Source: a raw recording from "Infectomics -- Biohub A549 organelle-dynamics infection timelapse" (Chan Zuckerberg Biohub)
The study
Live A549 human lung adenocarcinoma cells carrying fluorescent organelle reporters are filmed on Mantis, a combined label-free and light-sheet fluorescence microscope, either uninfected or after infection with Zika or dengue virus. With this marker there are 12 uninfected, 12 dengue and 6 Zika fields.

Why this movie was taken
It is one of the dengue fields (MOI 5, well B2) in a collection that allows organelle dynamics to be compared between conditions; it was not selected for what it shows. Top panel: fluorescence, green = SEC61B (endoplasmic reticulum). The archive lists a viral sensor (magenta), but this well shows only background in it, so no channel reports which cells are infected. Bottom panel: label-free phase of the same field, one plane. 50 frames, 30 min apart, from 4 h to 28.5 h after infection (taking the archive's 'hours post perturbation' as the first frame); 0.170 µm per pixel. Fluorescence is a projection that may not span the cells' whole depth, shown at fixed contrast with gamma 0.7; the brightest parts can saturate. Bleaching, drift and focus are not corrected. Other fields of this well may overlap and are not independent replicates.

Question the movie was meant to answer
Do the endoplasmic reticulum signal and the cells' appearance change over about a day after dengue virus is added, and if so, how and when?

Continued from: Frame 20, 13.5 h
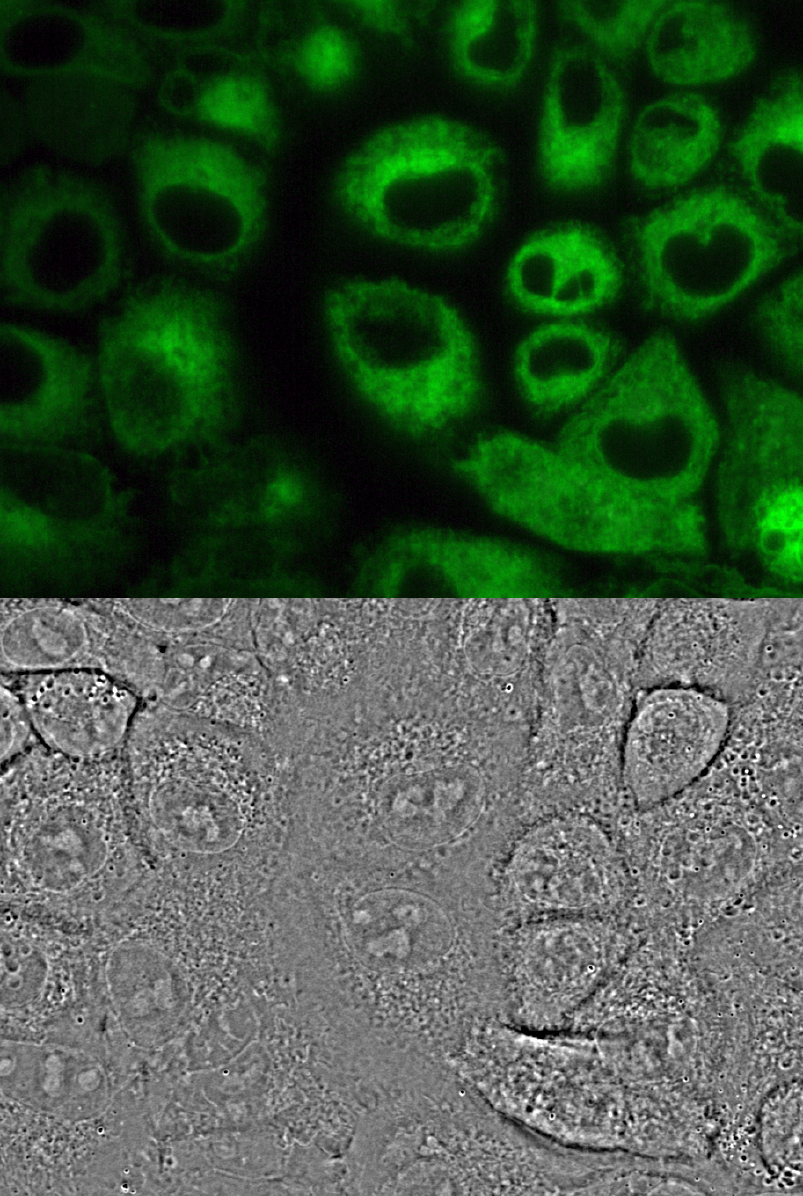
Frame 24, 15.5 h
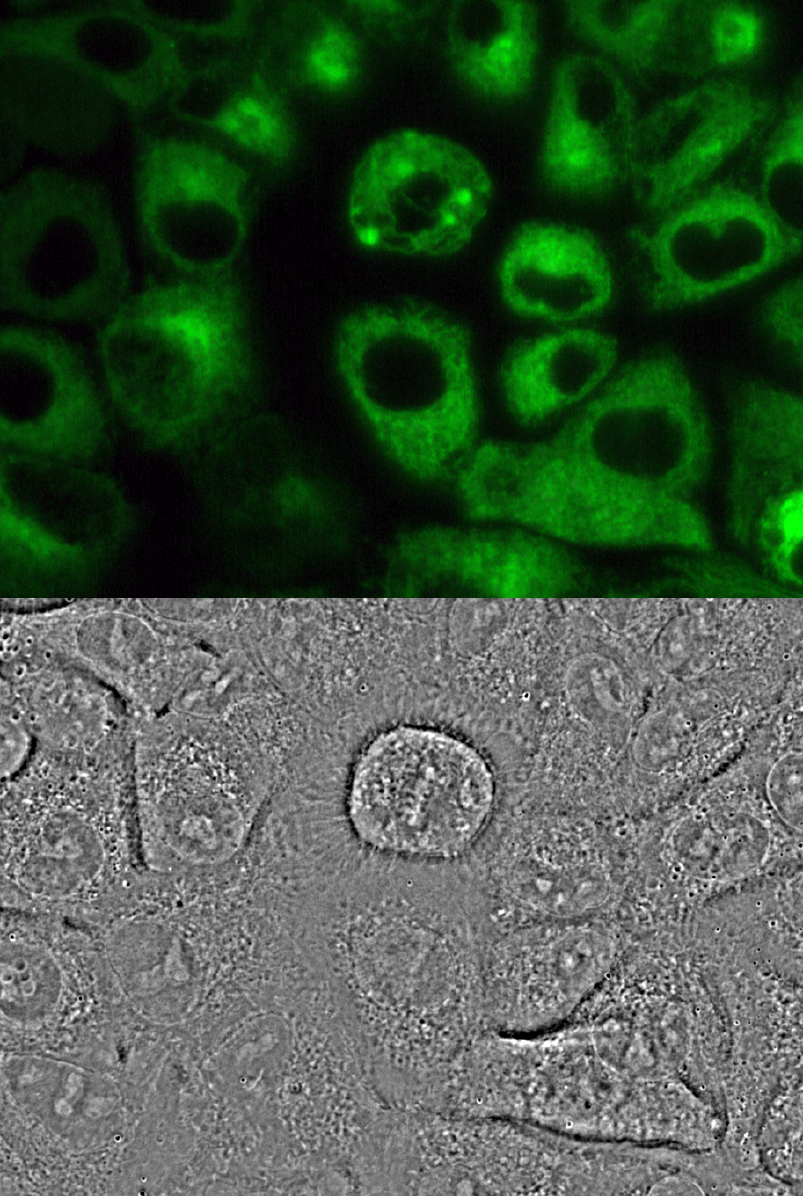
The large flat cell near the centre has entered mitosis abruptly: at 15 h it is still spread, with a smooth interphase nucleus, and by 15.5 h it is rounded, with a chromosome bar in phase. Fine radial lines around it are probably retraction fibres still holding it to the substrate. SEC61B has shifted from dense perinuclear ER to peripheral strands around a mostly cleared spindle region, as in other dividing cells. Its few clumps, about three times as bright as the rest of its ER, are unusual: the spheres at 9.5 and 13 h had none so bright. Their appearance with rounding makes gathered mitotic ER the simpler reading, but reporter aggregation or virus-induced membrane remodelling remains possible.

The earlier central daughters keep re-spreading. The upper one's SEC61B partition gives way to one lobed nuclear space by 15 h, favouring lobes over separate mis-segregated chromosomes, though sampling height could contribute. The lower one's nucleus moves off-centre, leaving ER massed on the other side. Near the top right, the compact daughter flattens by 14 h and SEC61B becomes more strand-like there. No shared ER change points to dengue.

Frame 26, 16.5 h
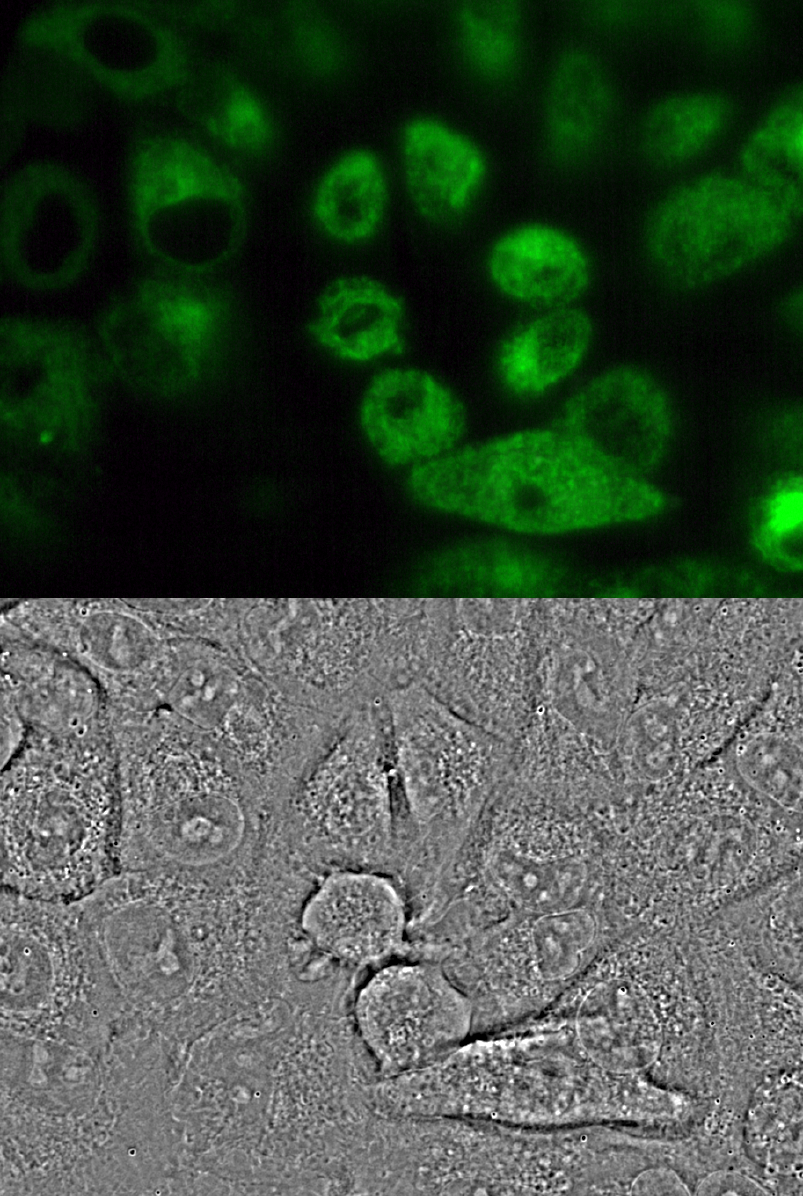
Two adjacent cells have now completed mitosis, both moving faster than the half-hour sampling can resolve. The rounded cell becomes a near-perfect sphere by 16 h, with SEC61B ringing a wide cleared spindle region. By 16.5 h it is two daughters, already flattening against a sharp shared border. The cell below it is spread with a smooth nucleus at 15.5 h and has a chromosome bar by 16 h. By 16.5 h it too is two daughters, still compact; the upper one has surface blebs, and SEC61B surrounds a narrow space, probably reassembling ER around its chromosomes.

Bright SEC61B clumps appear in this second cell only as it rounds. They are not evident in its daughters, and only weak patches remain in the first pair. That favours transient gathering of ER during mitosis over a lasting viral structure, though sampling height also changed and the spheres at 9.5 and 13 h had no such clumps.

The spindle-shaped cell extends about 7 µm toward the space its dividing neighbour vacated, probably a response to freed substrate. Elsewhere SEC61B veils many nuclei that phase shows intact, so fluorescence probably samples higher again. No shared ER change suggests dengue.

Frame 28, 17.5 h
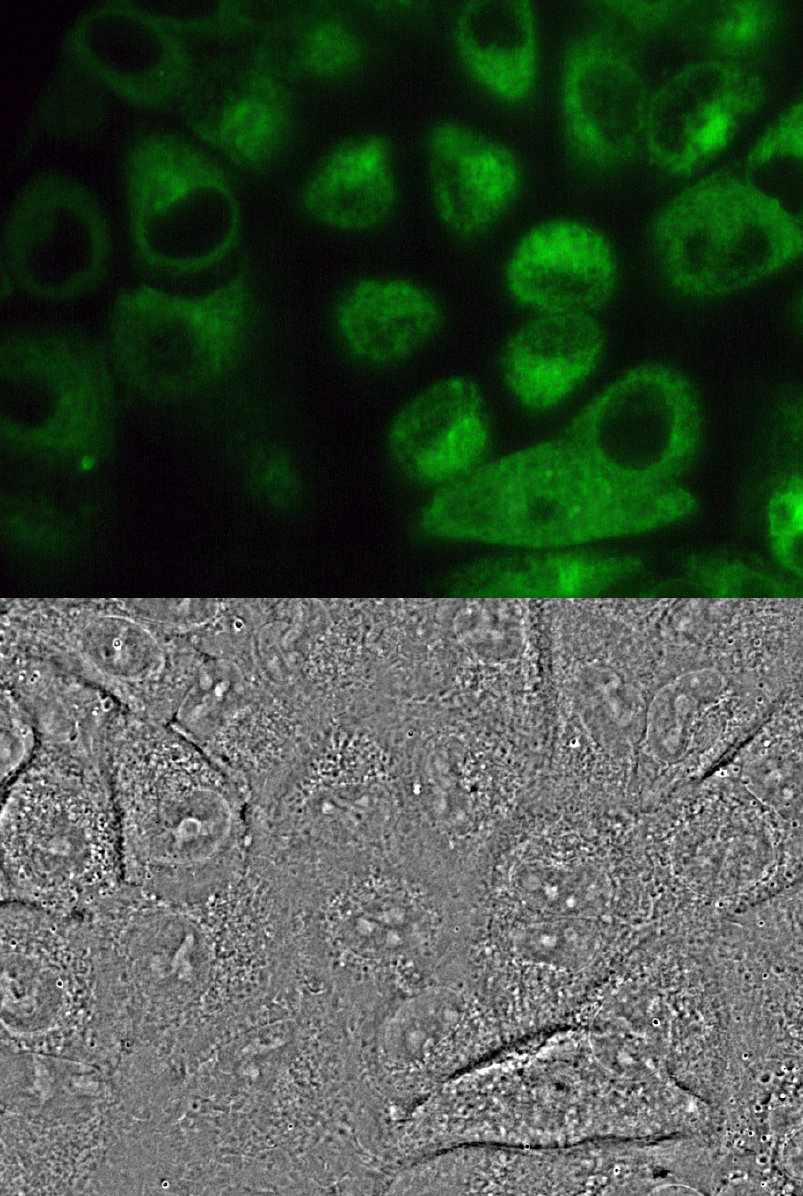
Both new sets of daughters are leaving mitosis, flattening and rebuilding interphase nuclei. The compact lower pair spreads within half an hour: the spheres, blebs and strong phase rims are gone by 17 h, and by 17.5 h each has a nucleus with nucleoli. The upper pair loses its sharp shared border more gradually as the cells flatten, with nucleoli emerging too. Probably cortical tension falls and adhesions regrow while chromatin decondenses.

The daughters born near 13 h are now nearly mirror images, with their nuclei toward the shared border and SEC61B massed on the far sides. This may be inherited from division, with ER gathered around centrosomes left at opposite spindle poles, so asymmetric perinuclear ER need not mean infection.

The spindle-shaped cell's end beside the new daughters withdraws a few micrometres, so its advance was brief. Nuclei clear sharply in several undivided cells at 17.5 h, consistent with lower sampling. The granules around the bright cell at the right edge are probably lipid droplets or vesicles; phase has shown similar ones there since the first hours, so they are not a new response. No shared ER change suggests dengue.

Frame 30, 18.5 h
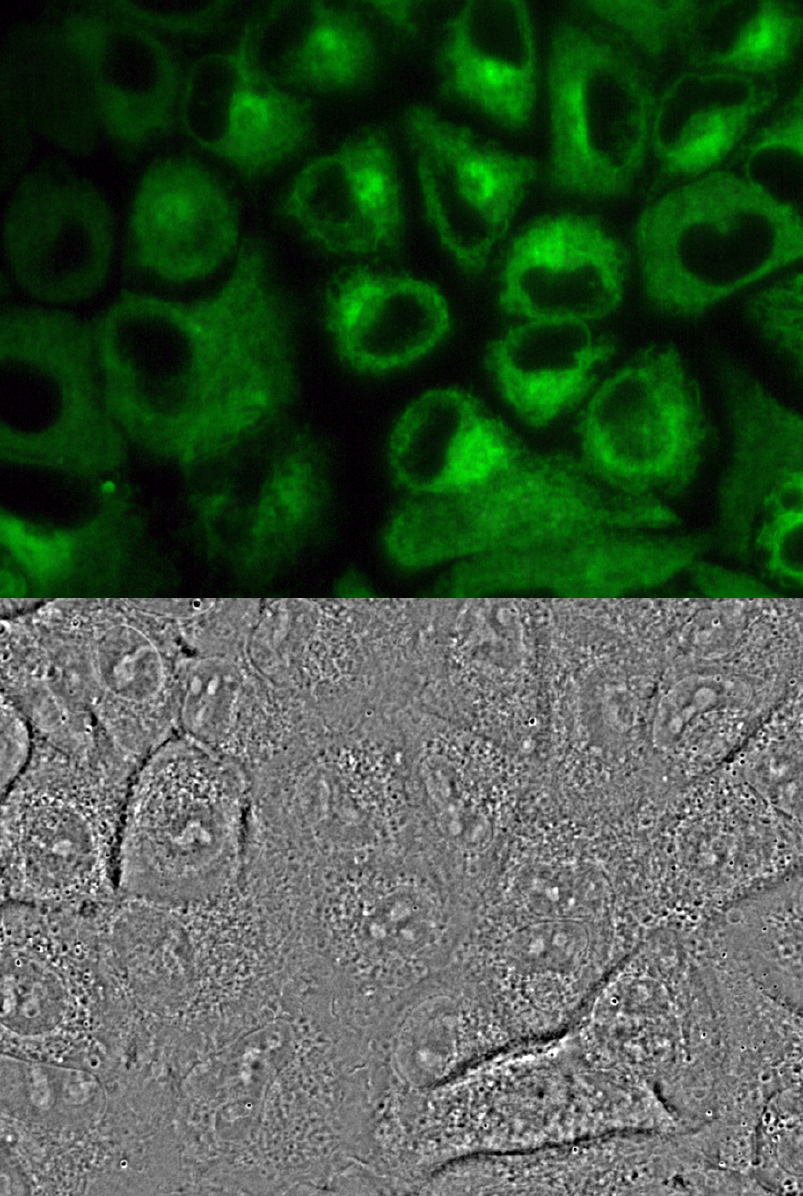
The ER in most cells is being sampled at a lower level rather than reorganizing. Between 18 and 18.5 h, nuclei and lacy margins emerge across the flat cells, while ER veils the nuclei of two cells with strong phase edges: a domed cell at the left (already clouding at 18 h) and the round-nucleus cell beside the spindle-shaped one. Phase still shows both nuclei with nucleoli, so the light probably now passes beneath nuclei held high in thicker cells. Their margins also sharpen and steepen, suggesting contraction; early mitotic retraction is possible, but neither has rounded up.

The daughters born near 13 h keep their mirrored layout, with SEC61B dense opposite the shared border. A flat cell to their right resolves two apparent nuclear holes into one notched nucleus. Compact ER masses beside many nuclei look brighter, but several were already present and the sampling change enhances them. Viral remodelling could contribute, yet nothing here requires it.

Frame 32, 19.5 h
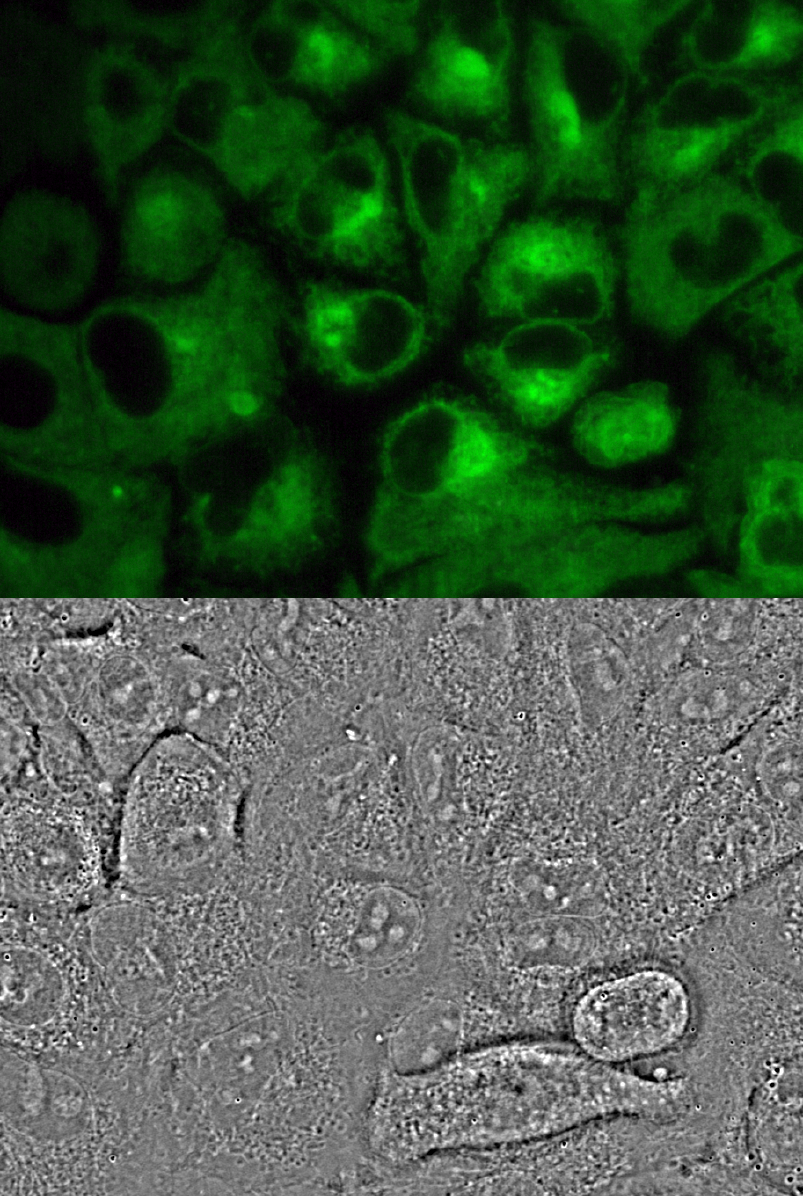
The round-nucleus cell beside the spindle-shaped one is rounding up, strengthening the mitotic-retraction reading raised at 18.5 h. By 19 h its sides have drawn in to a narrow, steep-edged triangle while SEC61B strands cover its nuclear region; by 19.5 h it is a smooth, compact oval with a strong phase rim. Probably adhesions release while cortical tension and internal pressure rise. SEC61B still fills most of its interior, and neither a chromosome bar nor a cleared spindle region is visible. It may therefore be in early mitosis, or sampled away from the spindle; detachment is still possible, though no blebs appear.

The domed cell at the left keeps its steep margins without rounding, so such edges alone do not predict division. The mirrored daughters retain their layout.

A small, round SEC61B-bearing body becomes distinct near a flat left-hand cell's edge. It could be a bleb, an ER whorl or a neighbour's fragment. No shared ER change points to dengue.

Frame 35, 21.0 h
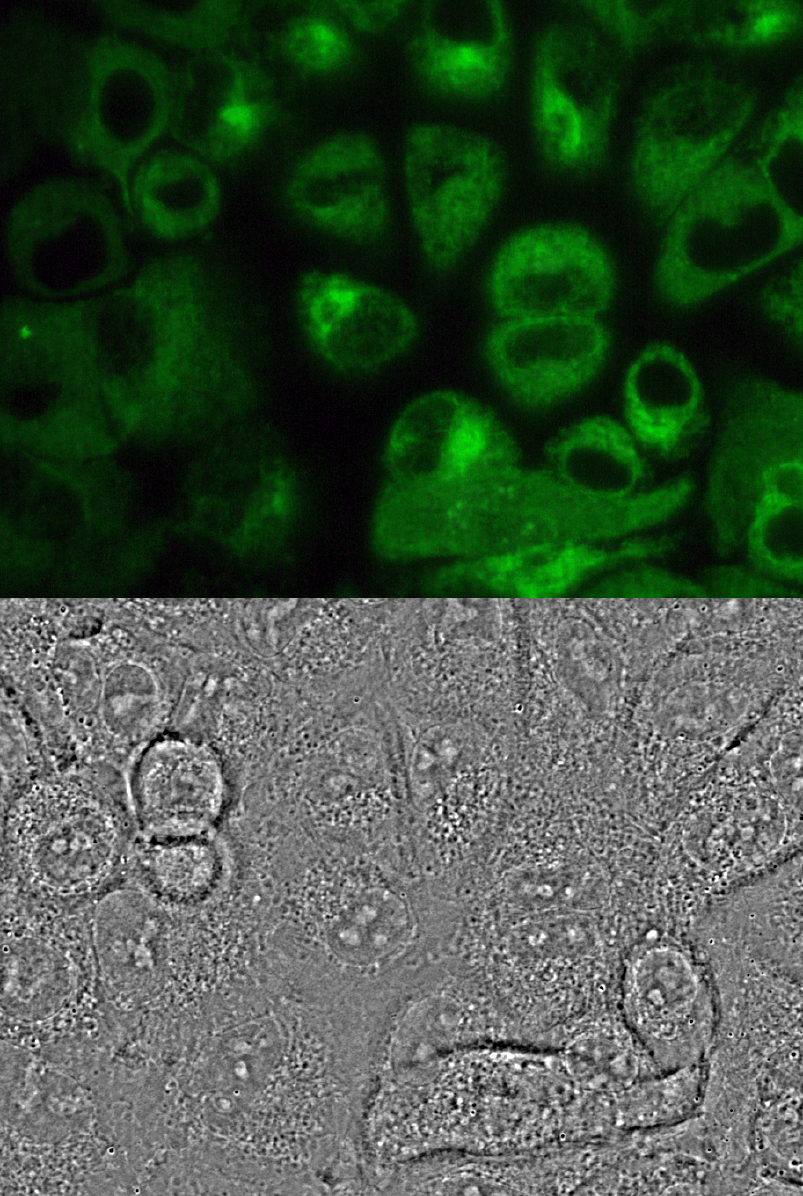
Both thick-edged cells have now divided, so the 19.5 h doubt about the domed left-hand cell was misplaced: its steep margins were slow mitotic retraction. It is a sphere by 20 h and two apposed daughters by 21 h. SEC61B surrounds an elongated cleared space in the upper daughter, while the smaller-looking lower one lacks a clear outline in fluorescence, probably because it sits at another height; unequal division remains possible.

The round cell beside the spindle-shaped one divides sooner, between 19.5 and 20 h, ruling out simple detachment. One daughter flattens almost at once, while its sister keeps a strong rim until about 20.5 h. Their nuclear spaces then enlarge inside SEC61B rings as nucleoli appear in the sister, probably through chromatin decondensation and import into rebuilt nuclei.

The mirrored daughters lose their dense ER caps as their nuclei veil, but margins elsewhere darken too, favouring higher sampling over dispersal. Small SEC61B puncta become clearer in the spindle-shaped cell; their identity is unknown, and they do not establish infection.

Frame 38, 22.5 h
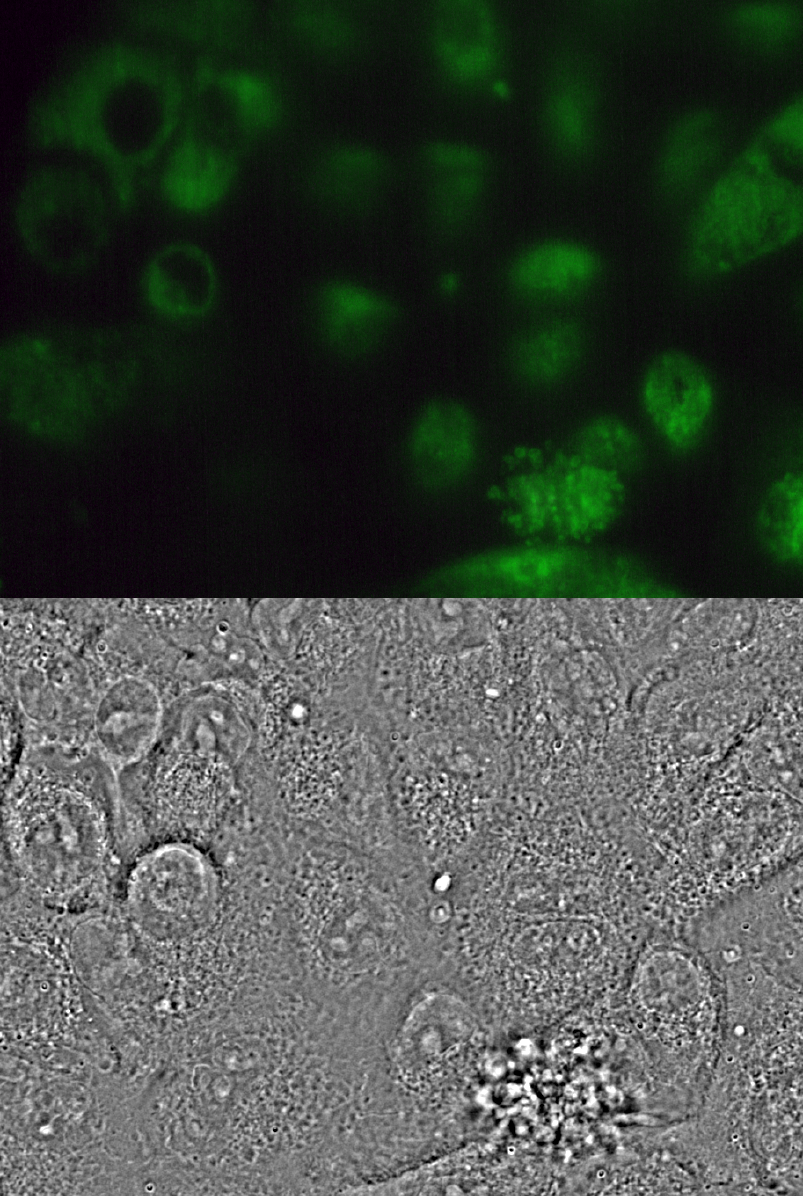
The spindle-shaped cell is dying, probably by apoptosis. At 22 h it is still elongated with smooth margins, but by 22.5 h it has collapsed into a tight cluster of blebs, leaving fine fibres at its former tip. SEC61B fills many of these blebs, so ER is being packaged into them rather than lost, which favours apoptosis over rupture. In other cells, caspase-activated ROCK drives such contraction and blebbing. Its puncta and a dark hole preceded death, but their role is unknown. Dengue could have triggered this; so could other stress, and one cell cannot decide. Small SEC61B-bearing bodies nearby appear from 21.5 h, so those did not come from this collapse.

At the left, the upper daughter flattens by 22 h, while its sister stays round. That sister now shows a clear SEC61B ring and substantial size, weakening the suggestion of unequal division. Elsewhere SEC61B dims and blurs while phase shows cells intact, so fluorescence probably samples too high to judge their ER.

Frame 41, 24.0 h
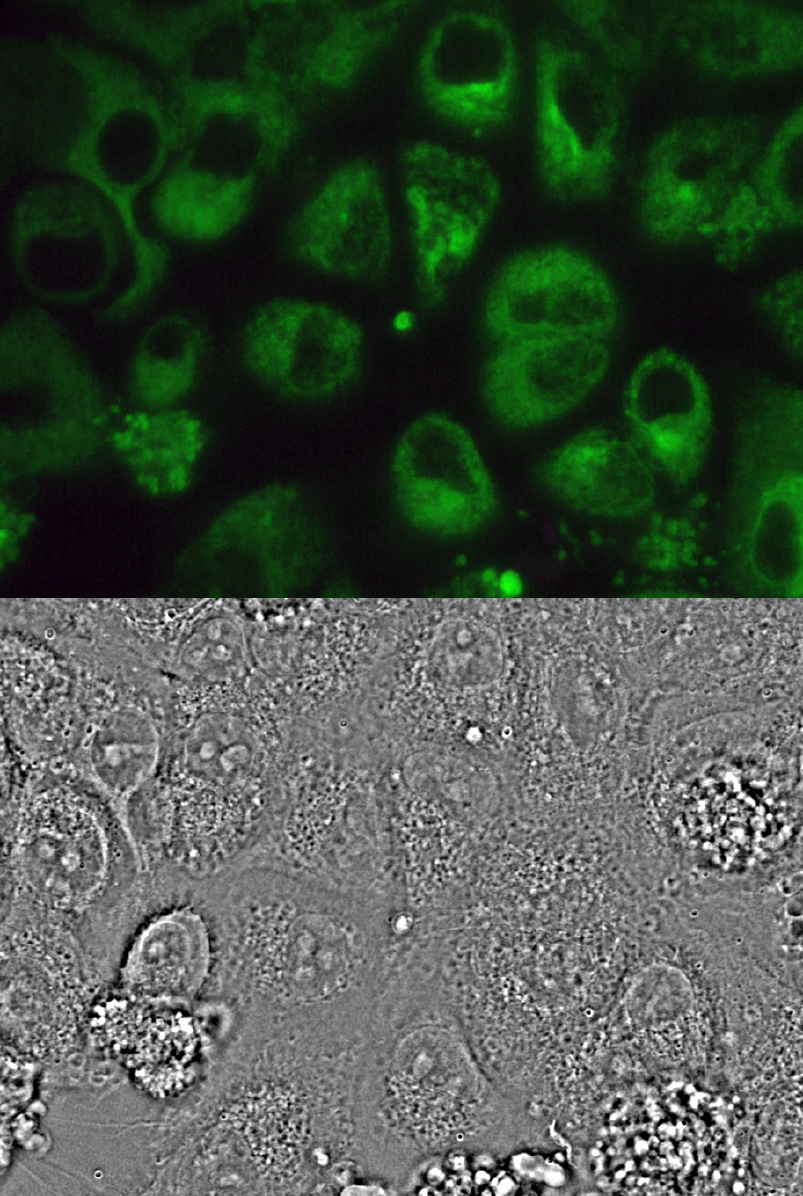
The sheet has shifted from isolated death to a cluster of deaths, with at least three more cells blebbing like the spindle-shaped cell. A flat cell below the round left-hand daughter collapses by 23 h. By 23.5 h the notched-nucleus cell at the upper right, spread half an hour earlier, has contracted to a SEC61B ring around its nucleus, ringed by blebs, while its upper neighbour stays spread. The large bottom-edge cell shows blebs and bigger blisters. More blebs enter at the left edge by 24 h. SEC61B still fills many blebs, again favouring apoptosis over immediate rupture. The spindle cell's remains move about 15 µm, probably pulled toward its anchored tip.

This timing strengthens the case for a shared trigger. Dengue is plausible at 23–24 h: two fields of an uninfected well, filmed in the same way, show no comparable cluster, which weakens light or routine culture stress without excluding a difference between wells.

The round daughter narrows but keeps nucleoli and an intact outline. Surviving neighbours show clear nuclei and dense perinuclear ER at 24 h as sampling improves, so no sheet-wide ER collapse accompanies the deaths. One central cell has coarse, patchy SEC61B, of unknown significance.

